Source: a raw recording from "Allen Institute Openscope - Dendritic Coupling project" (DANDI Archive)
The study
Awake, head-fixed mice, free to run on a wheel, are habituated to Gabor-patch sequences and natural movies whose patterns are violated in later sessions. Two depths of visual cortex are filmed together to ask whether coupling between apical dendrites and cell bodies depends on how well visual input matches predictions.

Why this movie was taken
It is one excerpt of many recordings, not chosen for its content, so it may be uneventful. Male mouse 656228 (Cux2-CreERT2;Camk2a-tTA;Ai93, 102 days old), anteromedial visual area; GCaMP6f in layer 2/3 pyramidal neurons brightens as calcium rises with activity. Left: nominal depth 46 µm, aimed at apical dendrites (may include upper somata). Right: 146 µm, aimed at cell bodies. Bright cells can ghost at the same spot in the other panel. Two-photon, 9.5 Hz, motion-corrected and denoised by the authors, 3 raw frames averaged per frame (about 0.3 s), contrast fixed separately per panel; 0 to 50.12 s; scale not recorded. Movies, with 1 s blanks between: 'flower' reversed 0.8-9.8 s; 'Touch of Evil' forward then reversed 10.8-19.8, forward 20.8-29.8, reversed 30.8-39.8; 'flower' reversed then forward 40.8-49.8. Mostly still; recorded running (2.5 s means, up to 8 cm/s) about 0-2.5, 7.5-10, 12.5-15 and 40-47.5 s.

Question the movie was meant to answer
Does activity in either plane change with the movies, their direction or running, and are the two planes related?

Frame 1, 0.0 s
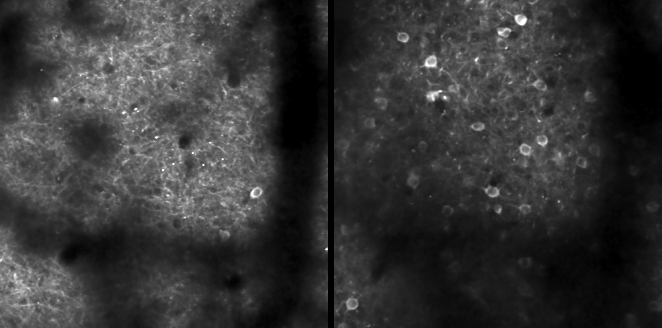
Layer 2/3 pyramidal neurons of the anteromedial visual area are being sampled at two points along their vertical axis. Their apical dendrites branch near the pial surface, where, as known from other work, they receive much feedback and modulatory input, while their cell bodies lie deeper, integrate dendritic and local input, and fire. Spikes open calcium channels, and dendritic spikes or synaptic input can raise calcium locally, so GCaMP6f can report both compartments. The experiment asks whether the two are coupled differently when visual input matches or violates expectation, with running as an added influence on arousal and gain.

The shallow plane holds a dense felt of fine processes with small bright puncta, probably dendrites cut in cross-section or short active segments, plus one bright soma with no equally bright partner at the same spot in the deep plane, so probably a real upper layer 2 neuron. The deep plane shows scattered somata as rings because GCaMP is largely excluded from the nucleus, as expected in healthy cells. Blood vessels carry no indicator and shadow the tissue beneath them.

The screen is blank before the first clip, and the mouse is recorded as running. A few cells outshine their neighbours, but one frame cannot separate firing from high expression, so this is only a baseline.

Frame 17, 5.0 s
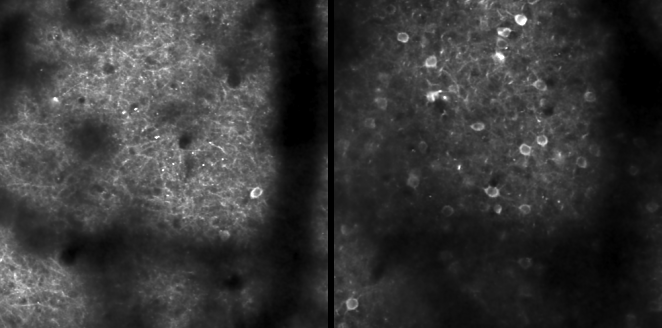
Individual layer 2/3 neurons are activating separately while the rest of the population stays near baseline, the sparse firing typical of these cells in other studies. A deep soma bright at the start peaks at 0.3 s and falls most of the way back within about a second, so much of its brightness was activity rather than expression. Meanwhile, at about 0.6-1.3 s, a deep segment near an oval soma and five or six short, separate shallow segments light together. They do not overlie one another, so ghosting is unlikely; one neuron's trunk and tuft crossings would explain it, though co-active cells remain possible.

At 3.2-4.1 s a compact deep site flares, and towards its end a straight shallow process brightens faintly with a few fine deep neurites. At 5.0 s another deep soma, which barely stood out at 4.1 s, is intensely bright, probably a spike burst admitting calcium faster than pumps and buffers can clear it. The shallow plane shows only a faint echo at that spot, about a tenth as strong, so the signal arises in the deep plane.

The bright shallow soma holds steady. Reversed 'flower' began and running subsided without any evident population-wide change, so no activation can be assigned to either.

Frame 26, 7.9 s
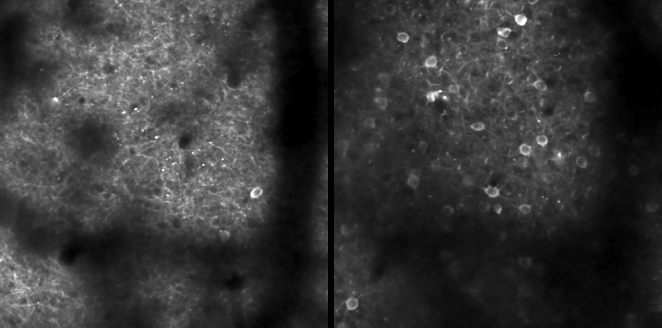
The neuron that fired near 5 s has returned to rest. Its calcium peaks at about 5.4 s, is already falling at 5.7 s, is clearly lower by 6.0 s and near baseline by 6.9 s. The short peak suggests spiking lasted a few hundred milliseconds, and the fast fall then fits calcium being pumped out and leaving GCaMP6f. Neighbouring somata barely change, so its burst did not spread visibly through the population.

As this soma recovers, scattered puncta in the shallow plane brighten together at 6.3-6.9 s, some in short rows, and are gone by 7.6 s. Their shared timing suggests one neuron's process, either boutons along an axon or active dendritic sites, so the shallow puncta need not all be dendritic. One small deep punctum follows the same time course at a place where the shallow plane is dark, so the process probably reaches both depths. No deep soma flashes with them, leaving their parent cell unknown.

At 7.6 s a compact spot within a diffuse deep structure lights up, then starts to dim, probably a neurite. Running resumes around then, but one event cannot establish a link.

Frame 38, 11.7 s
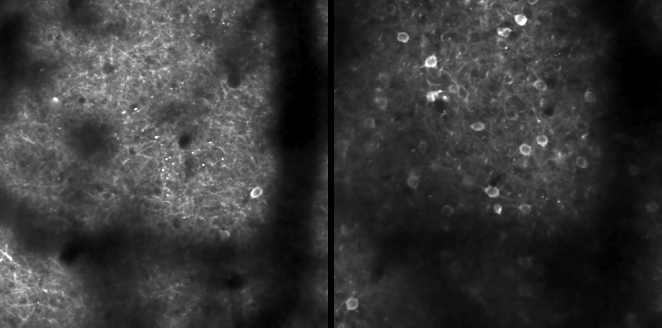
Several separate elements become active within about a second of 'Touch of Evil' starting at 10.8 s. They follow the quietest stretch so far, which spans the end of 'flower', the blank and a bout of running, so that running did not raise activity visibly in either plane. From 11.3 s, a continuous, branching process in the shallow plane, in the tissue beyond the large vessel shadow, stands out from the felt, with a small second bright site nearby. Its branching suggests an apical dendrite carrying calcium along a segment, either from back-propagating spikes or a local dendritic event. Some scattered shallow puncta also brighten.

In the deep plane, the ring-shaped soma that was active at the very start brightens sharply again and a smaller one brightens modestly, probably through spiking, while most neighbours hold steady. Neither lies beneath the active dendrite, so shared timing does not show that they belong to one neuron; the parent soma may lie outside the field or plane.

Recorded running ended by about 10 s, so locomotion is an unlikely immediate trigger. Clip onset is plausible, but one coincidence cannot separate it from spontaneous activity.

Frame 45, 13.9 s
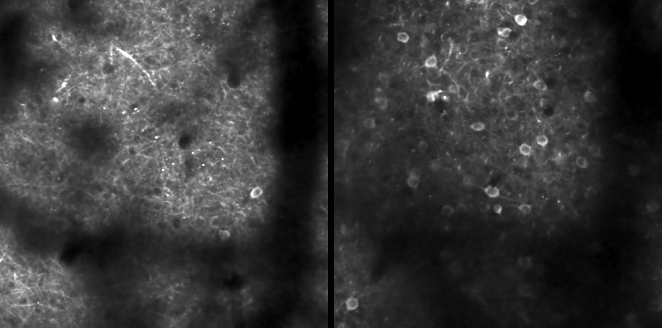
A shallow dendrite is now carrying a strong calcium signal without any deep soma flashing alongside it. A straight process, previously just visible, brightens at 13.6 s and is intense along its length by 13.9 s, while a neighbouring row of puncta and two separate fragments nearer the field's edge light up too. The shared onset suggests branches of one tuft dipping in and out of the plane, driven by back-propagating spikes from an unseen soma or by a dendritic spike, though several cells could be co-active. Deep neurites light in the same frames: the compact site that flared near 3.5 s, a short branch beneath the dendrite, and others where the shallow plane stays dark. Ghosting therefore cannot explain them all; some are probably a trunk or other branches of the same neuron.

Earlier, scattered shallow puncta and a short deep element flash together at about 12.6-13.6 s, as running begins. The deep soma that was rising at 11.7 s peaks around 12.3 s and is near rest by 13.6 s, just as the dendrite ignites, so its burst is an unlikely source. The branching process beyond the vessel has also faded.

Most somata stay unchanged, so any influence of running is selective or coincidental.

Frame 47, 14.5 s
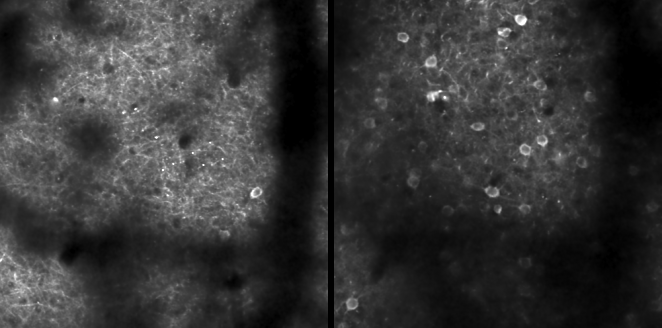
The active shallow dendrite is clearing its calcium, ending a brief event. The straight process falls to about two fifths of its peak by 14.2 s and about a tenth by 14.5 s, while the fragments near the field's edge fade over the same interval. This shared decline strengthens the case for one tuft driven by a single brief burst or dendritic spike, though synchronous cells remain possible. Segments along the dendrite differ somewhat in how fast they fade, but with no steady gradient from one end to the other, so nothing here shows which end received more calcium or which is thinner. The compact bright spot beside the edge fragments barely changes, so it is probably not part of this event.

The deep neurites fade in step, including those lying where the shallow plane was dark, which fits branches of one neuron spanning both planes better than ghosting. Deep somata hold steady, so no somatic partner has appeared. Running and the clip both continue, so neither sustains this dendrite's activity.

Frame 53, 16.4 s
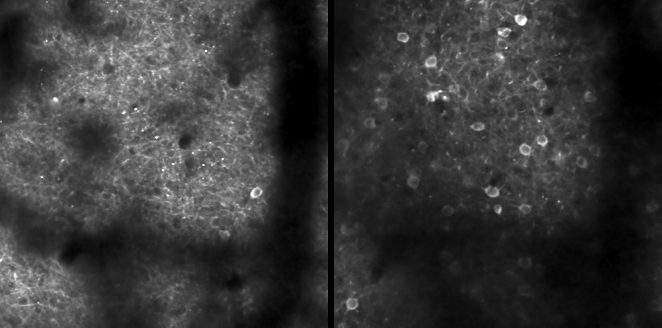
The soma that fired near 5 s is active again, with a slower rise than before. Below the pair of bright somata near the field's edge, it begins to brighten around 14.8-15.1 s, climbs to a peak at about 16.1 s and is fading by 16.4 s. A climb over more than a second probably reflects repeated or irregular spiking, where the first bout reached its peak within about 0.4 s. The signal fills one side of the cell most strongly, which suggests the plane grazes this soma or the base of a dendrite. The shallow plane shows no clear matching flash at that spot, so ghosting is unlikely.

From 15.4-15.8 s, while this soma is still active, small puncta brighten in the shallow plane at widely separated sites, and several remain visible at 16.4 s. They could be boutons of one axon, scattered tuft crossings or several active cells. The overlap in time hints at a link between planes but traces no connection.

Other ring-shaped somata hold steady. Recorded running ends near 15 s while the clip continues, and neither produces a population-wide shift.

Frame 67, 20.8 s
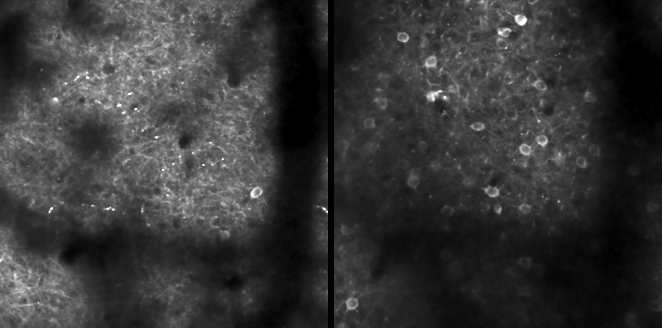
A set of fine processes in the shallow plane becomes active together after about two quieter seconds. At 20.8 s, beaded rows of puncta are bright in the upper tissue and along the vessel shadow below, with more at the far edge beyond the large vessel. All were faint or invisible at 20.2 s and already about half bright at 20.5 s. Their beading, spread and shared onset favour boutons of one branching axon, or several co-active axons, though dendritic crossings remain possible. No deep soma flashes with them. Their rise begins before "Touch of Evil" forward starts at 20.8 s, so its content cannot have triggered it; activity arising during the blank fits better.

Earlier, a small deep soma beside a larger steady one peaks at 17.0 s and has mostly recovered by 18.0 s, probably a short spike burst. In the same moments, at 17.0-17.3 s, several shallow puncta flash, including those that lit at 12.9 s, so they are probably a recurring co-active group; the coincidence with the soma is a temporal link only. The soma that peaked at 16.1 s also finishes recovering. No running is recorded, so none of these events needed locomotion.

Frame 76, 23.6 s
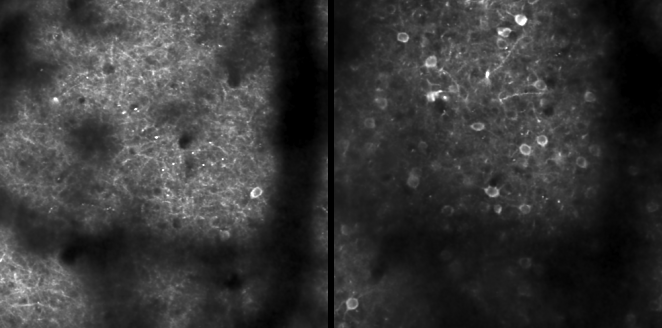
Two fine processes in the deep plane are now active together, probably dendrites of a single neuron whose soma lies just outside the plane. A compact site near the middle of the cell-rich tissue, which had also flared at 3.5 and 13.9 s, starts to brighten at 22.7 s. The second process, beaded and running sideways nearby, emerges at 23.3 s. By 23.6 s both are intense, and a thin branch stretches from the compact site toward the pair of bright somata. The inner ends of the two processes lie close together, which fits dendrites radiating from one hidden cell, with the compact site a thick dendritic base. The weak start and later surge suggest added spikes, though local dendritic events or two cells remain possible. Neighbouring ring-shaped somata show no matching rise. The shallow dendrite that lit with the compact site at 13.9 s stays dark now, although the compact site is even brighter, so activity here does not always accompany that dendrite.

The shallow beaded rows had largely faded by 21.8 s, so their shared activity was brief. The forward clip has run for nearly 3 s without recorded running, so a visual response is possible here but untested.

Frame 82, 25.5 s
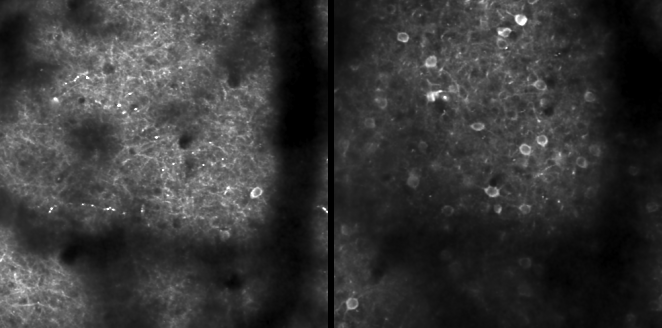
The beaded shallow processes that flashed at 20.8 s are active again, at the same sites. The upper rows, the row along the vessel shadow and the puncta beyond the large vessel are faint at 24.6 s, bright together by 24.9 s and still bright at 25.5 s. Repeated co-activation of such widely spaced beads strengthens the case for boutons of one branching axon, or a consistently co-active group. The first bout began just before the clip and this one about 4 s into it, with no recorded running, so neither locomotion nor one particular image explains both.

The two deep processes had already cleared, dimming together at 24.0 s and nearly gone by 24.3-24.6 s. Their matched decline supports a shared parent neuron, but they faded before the beads lit up.

At 25.5 s a short deep process below the paired central somata brightens, as do a small shallow site beside the bright soma and, more faintly, a dim deep soma at the edge of the cell-rich tissue. The two sites do not overlie each other or the soma, so ghosting is unlikely and one neuron's branches are possible but unproven.

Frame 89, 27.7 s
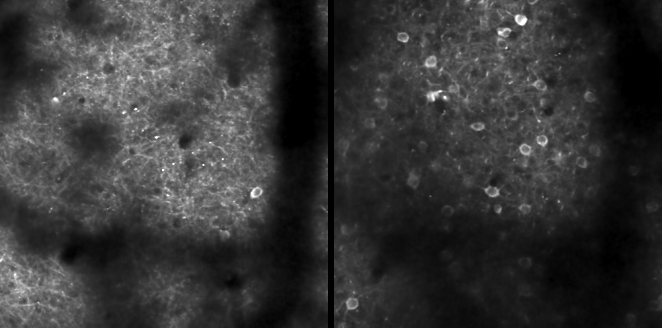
A dim soma at the edge of the cell-rich deep tissue is probably firing in two short bursts, with a neurite and a shallow site following it. The soma brightens at 25.8 s, sags by 26.5 s and peaks again at 27.1 s. The short deep process, which runs toward it, and the small shallow site beside the bright shallow soma show the same double rise. Neither overlies the soma or the other, so leakage between planes does not explain the match; the process is probably a dendrite of this cell and the shallow site perhaps part of its tuft. No continuous branch links the two depths, so a second co-active cell remains possible.

The co-active shallow beads are meanwhile clearing their calcium. The upper rows, the row along the vessel shadow and the beads beyond the large vessel all dim by 26.2 s and are reduced to faint remnants by 27.1 s, as expected if one axon's boutons were filled by a short spike train and then cleared, though a synchronous group remains possible. Other puncta among them hold steady through both bouts, so they are probably not part of this group. Most ring-shaped somata stay at baseline, and the forward clip continues without recorded running.

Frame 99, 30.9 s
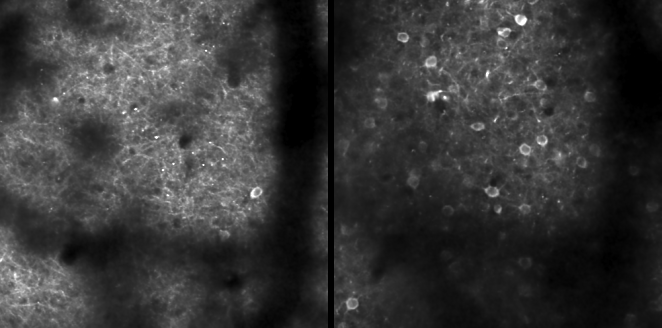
A hidden deep neuron is probably active again, filling several of its dendrites with calcium at once. After nearly three quieter seconds, a compact deep site is only faint at 30.3 s but intense by 30.9 s, along with a sideways process and a thin branch toward the bright soma pair. These are the elements active at 23.6 s. Their repeated co-activation strengthens the case for one parent neuron, although no ring-shaped soma brightens to identify it. The first bout came mid-clip; this one comes as the reversed clip has barely begun, so a response to its content is unlikely.

The short segment near the oval soma also lights at 30.9 s. It was active without this group at 0.6 s, together with several shallow segments that now rise only faintly, so it probably belongs to another cell.

A separate small deep neurite brightens at 29.9 s and soon fades. Shallow puncta beside the upper vessel shadow also light by 29.9 s and persist, probably boutons or dendritic crossings. They precede the deep surge by up to a second, which argues against simple ghosting but establishes no coupling. No running is recorded, and the wider population stays at baseline.

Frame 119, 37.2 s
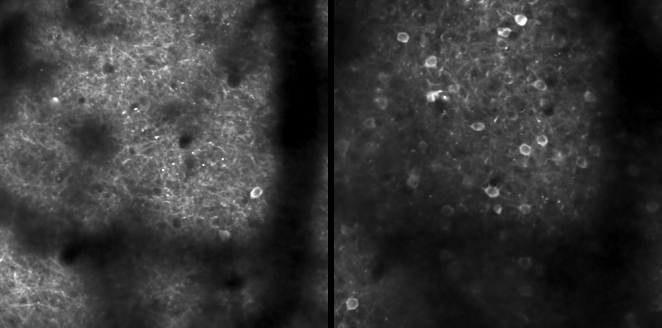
Several deep somata fire in turn, and a shallow tuft fires between them. A soma that had stayed dim throughout brightens with a thin neurite at 32.2 s and fades by 33.4 s. At 32.8-33.4 s the dim soma at the tissue edge is active again with its deep process; a different shallow segment now lights strongly with it, and the earlier shallow site only faintly.

At 34.0 s the straight dendrite and edge fragments of 13.9 s are intense again, so they form a reproducible unit, probably one tuft invaded by back-propagating or dendritic spikes. By 35.0 s it has cleared. The compact deep site, sideways process and branch beneath the dendrite join it, yet the compact site fired without the dendrite at 23.6 and 30.9 s, meaning variable coupling or different cells.

At 35.0-35.9 s two deep somata that had each burst before, near 5 and 17 s, fire together, as a continuous shallow process beyond the large vessel lights. This is one coincidence, not a traced connection. From 35.6 s the deep segment near the oval soma and the same separate shallow segments as at 0.6 s are active together again, strengthening the case for one neuron reaching both planes. No running is recorded, so none of these events needs it.

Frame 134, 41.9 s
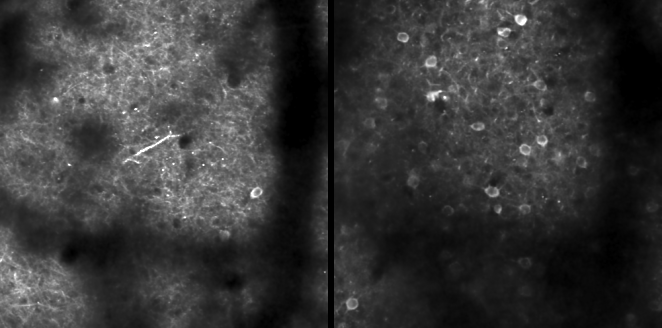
A shallow dendrite has just filled with calcium along a continuous, branching length beside a small vessel. It is barely visible at 41.0 s, faint at 41.6 s and intense by 41.9 s, forked at both ends, so this is probably a spike invading the branch rather than input at isolated sites. It lies apart from the straight process of 13.9 and 34.0 s, runs in a different direction and lights without the deep compact site, so it is a different dendrite. No ring-shaped soma flashes with it, so its parent remains hidden.

Smaller events come first. At 37.2-38.1 s the deep segment near the oval soma and several separate shallow segments light together for a third clear time, rising and falling in step. They are not stacked, so one neuron's branches at both depths, or a tightly co-active pair, fits better than ghosting. From 39.7 to 40.7 s, spanning the blank, the dim edge soma, its deep process and one shallow segment repeat their joint activity of about 33 s.

The dendrite fires about a second into reversed 'flower', as slow running begins. Those influences cannot be separated here, and the wider population stays unchanged.

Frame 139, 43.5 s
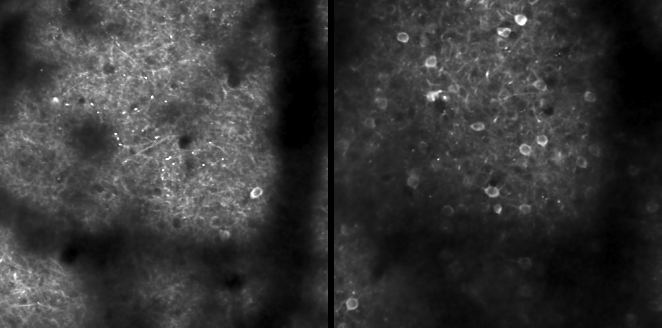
The shallow dendrite is clearing its calcium as a separate set of fine processes becomes active. The dendrite stays intense through 42.2 s, declines from 42.6 s and is a faint line by 43.2-43.5 s. Its forks look dimmer sooner than the shaft, but the shaft is at the display ceiling at its brightest, which hides its early decline, so a difference in clearance cannot be read here.

Beads along the round vessel shadow begin to appear at 42.9 s and strengthen through 43.5 s, together with a row in the tissue above the shadow and a cluster below the dendrite. They occupy the sites that flashed at 6.3-6.9 s, not those of 20.8 and 24.9 s, and the same deep punctum lights with them. This is therefore probably a second axon, or co-active group, reaching both depths. The beads rise as the dendrite falls, arguing against one shared event, though a lagged relation is possible.

The compact deep site stays dark while the dendrite clears and begins to flare only at 43.5 s, alongside the segment near the oval soma. Ring-shaped somata hold steady. Running is recorded now but was absent during the earlier bout of these beads, so it is not required.

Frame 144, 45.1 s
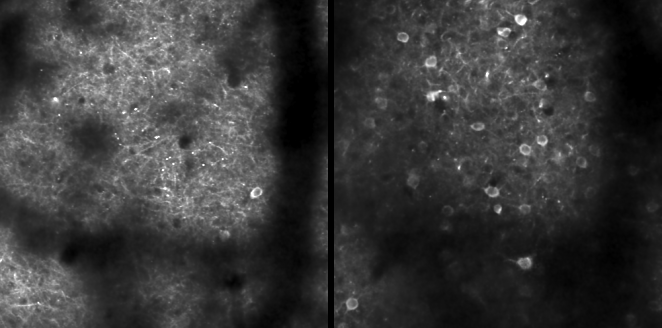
Both planes are now busier than at any earlier moment. At 43.8 s nearly thirty separate shallow elements are bright, where a handful is usual, and the deep plane follows with its own peak at 45.1 s. The rise coincides with the fastest recorded running and with reversed 'flower', which cannot be separated.

The tuft that fired at 13.9 and 34.0 s contributes a third bout. Its straight process and edge fragments ignite together at 43.8 s, begin to dim by 44.1 s and are near baseline by 44.8 s. The compact deep site, the branch beneath the dendrite and other deep neurites again rise with it, several where the shallow plane is dark, which ghosting cannot explain. The compact site then flares once more at 45.1 s without the tuft.

A deep soma beside the large vessel begins to brighten at 44.8 s and is intense by 45.1 s, with a short proximal dendrite visible, probably through a spike burst. Nothing matches it in the shallow plane, where the vessel shadow could hide its dendrites. Several short shallow and deep segments also light by 45.1 s, without a traceable connection. The beads persist but weaken, and most somata stay unchanged.

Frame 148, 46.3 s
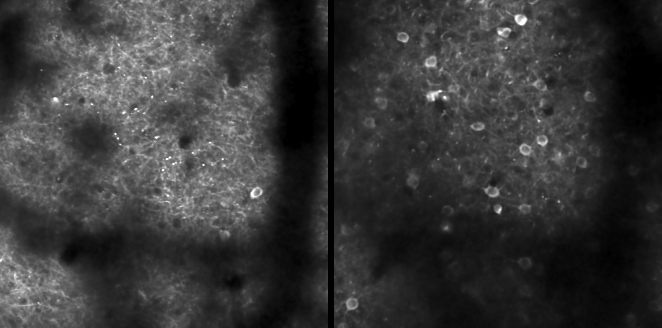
The deep soma beside the large vessel is clearing its calcium after a brief burst. It is intense at 45.1 s, clearly dimmer by 45.4 s and near baseline by 46.0 s, and its proximal dendrite fades with it. This fits a few spikes rather than sustained firing. Several deep neurites that lit with it crest at 45.4 s and fade by 46.3 s, so the broad surge in the deep plane is passing.

As this soma recovers, a compact deep element at the edge of the vessel shadow, faint until 45.4 s, lights sharply at 45.7 s and by 46.3 s has lost about half of that rise. Its bright core within a diffuse halo suggests a dendrite or the cap of an out-of-plane soma. Short shallow segments light in the same moment and fade sooner, but they lie well to one side, so one neuron is possible but unproven.

Short shallow segments lit at 45.1 s have mostly dimmed, whereas the beads along the round vessel shadow sharpen again by 46.3 s, and their deep punctum brightens with them, so the same group is starting another bout.

If 'flower' changes direction midway, that falls near 45.3 s: after the soma's burst but just before the compact element's. One such coincidence, during running, shows no direction response.

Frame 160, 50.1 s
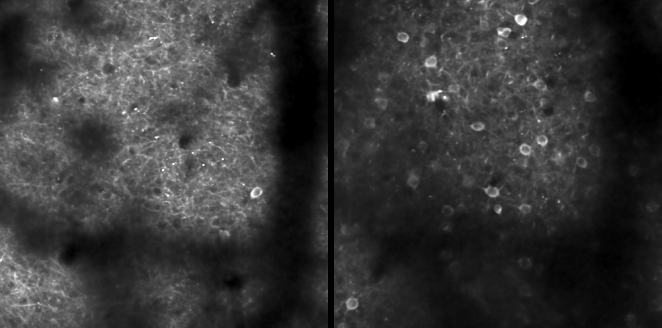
The beaded group is ending another bout: beads along the round vessel shadow dim by 47.0 s and are nearly gone by 47.6 s, while persistently bright puncta among them remain. These sites were active near 6.5 s without running and now with it, so running is not required.

In the deep plane, the compact element at the vessel-shadow edge never fully recovers, rises again at 47.3-47.6 s, stays raised to about 49 s and is near baseline by 50.1 s, so its activity is sustained over several seconds. The small soma that burst at 17.0 and 35.3 s has been mildly raised since 43.5 s; it peaks again at 47.6-47.9 s and falls slowly, probably after a further spike burst. The two rise together now, but shared timing alone does not connect them.

Short shallow processes then take turns: one near the upper edge grows brighter from 48.9 to 50.1 s, while another flashes only at 49.5 s. No deep soma flashes with them. Running has stopped and the clip ends at 49.8 s as activity in both planes declines from its peak near 44-45 s. Overall, activity is sparse and recurring, with several repeated links between planes but no clear effect of movie or direction.

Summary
Layer 2/3 pyramidal neurons combine input reaching their superficial dendrites with input nearer the cell body. Spikes or dendritic events admit calcium, GCaMP6f reports it, and pumps and buffers restore rest. Here activity was sparse, brief and strongly recurrent. One deep soma burst near 5.4, 16.1 and 35.3 s, a second at 0.3 and 12.3 s, a small one at 17.0, 35.3 and 47.9 s, and others once (32.2, 45.1 s), while most neighbours stayed near baseline. In the shallow plane one probable tuft fired at 13.9, 34.0 and 43.8 s, and a different branching dendrite around 42 s. Two separate beaded groups, probably axons, were active at 20.8 and 25.2 s, and at 6.6, 43.8 and 46.3 s. A compact deep site and sideways process lit together repeatedly, including 23.6, 30.9, 34.0 and 43.8 s.

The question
The movie answers this only partly. No consistent change followed clip, direction or running. The most active moment in both planes (about 43-46 s) coincided with the fastest running, 8 cm/s, and with 'flower', but an earlier 5 cm/s bout (7.5-10 s) was the quietest stretch, and another recording of this mouse without running reached similar shallow activity, so running is not required. The beads rose at 20.5 s, before their clip began.

The two planes are related for particular elements. A deep segment near an oval soma and several separate shallow segments rose together (0.6, 36, 37.8 s; correlation 0.94). The tuft's three bouts each came with deep neurites (correlation about 0.8-0.9 for several). A dim deep soma at the tissue edge, its deep process and two shallow sites were co-active around 25.8-27.1, 33.1 and 40.3 s. Leakage from shallow to deep is only a few per cent, and many of these sites do not overlie one another, so ghosting does not explain them. They are candidate dendrite-soma or trunk-tuft pairs, but no branch was traced between planes, and whether prediction alters their coupling cannot be judged from so few events.

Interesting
1. The beaded groups probably include axons, and one has a deep punctum that follows it (correlation 0.92), so the shallow plane may not report dendrites alone. I am moderately confident. A soma-and-dendrite-targeted indicator could test it.

2. The compact deep site lit in every clear tuft bout, yet also fired without the tuft at 23.6, 30.9 and 45.1 s. In layer 5 neurons of primary visual cortex, nearly all tuft events also appear in the soma, while around 40% of somatic events fade before reaching the tuft [PMC6974354]. The same asymmetry could operate here, although the site's largest event (23.6 s) was one that spared the tuft, so two cells remain possible. My confidence in shared identity is low. Tracing the processes through a z-stack would decide.

3. The dim edge soma was accompanied mainly by one shallow site at 25.8 s and mainly by another at 33.1 and 40.3 s. If all belong to one neuron, its tuft branches are recruited differently from bout to bout; alternatively, different partner cells are involved. I am only modestly confident. Many more bouts, with the cell filled and reconstructed, would test it.

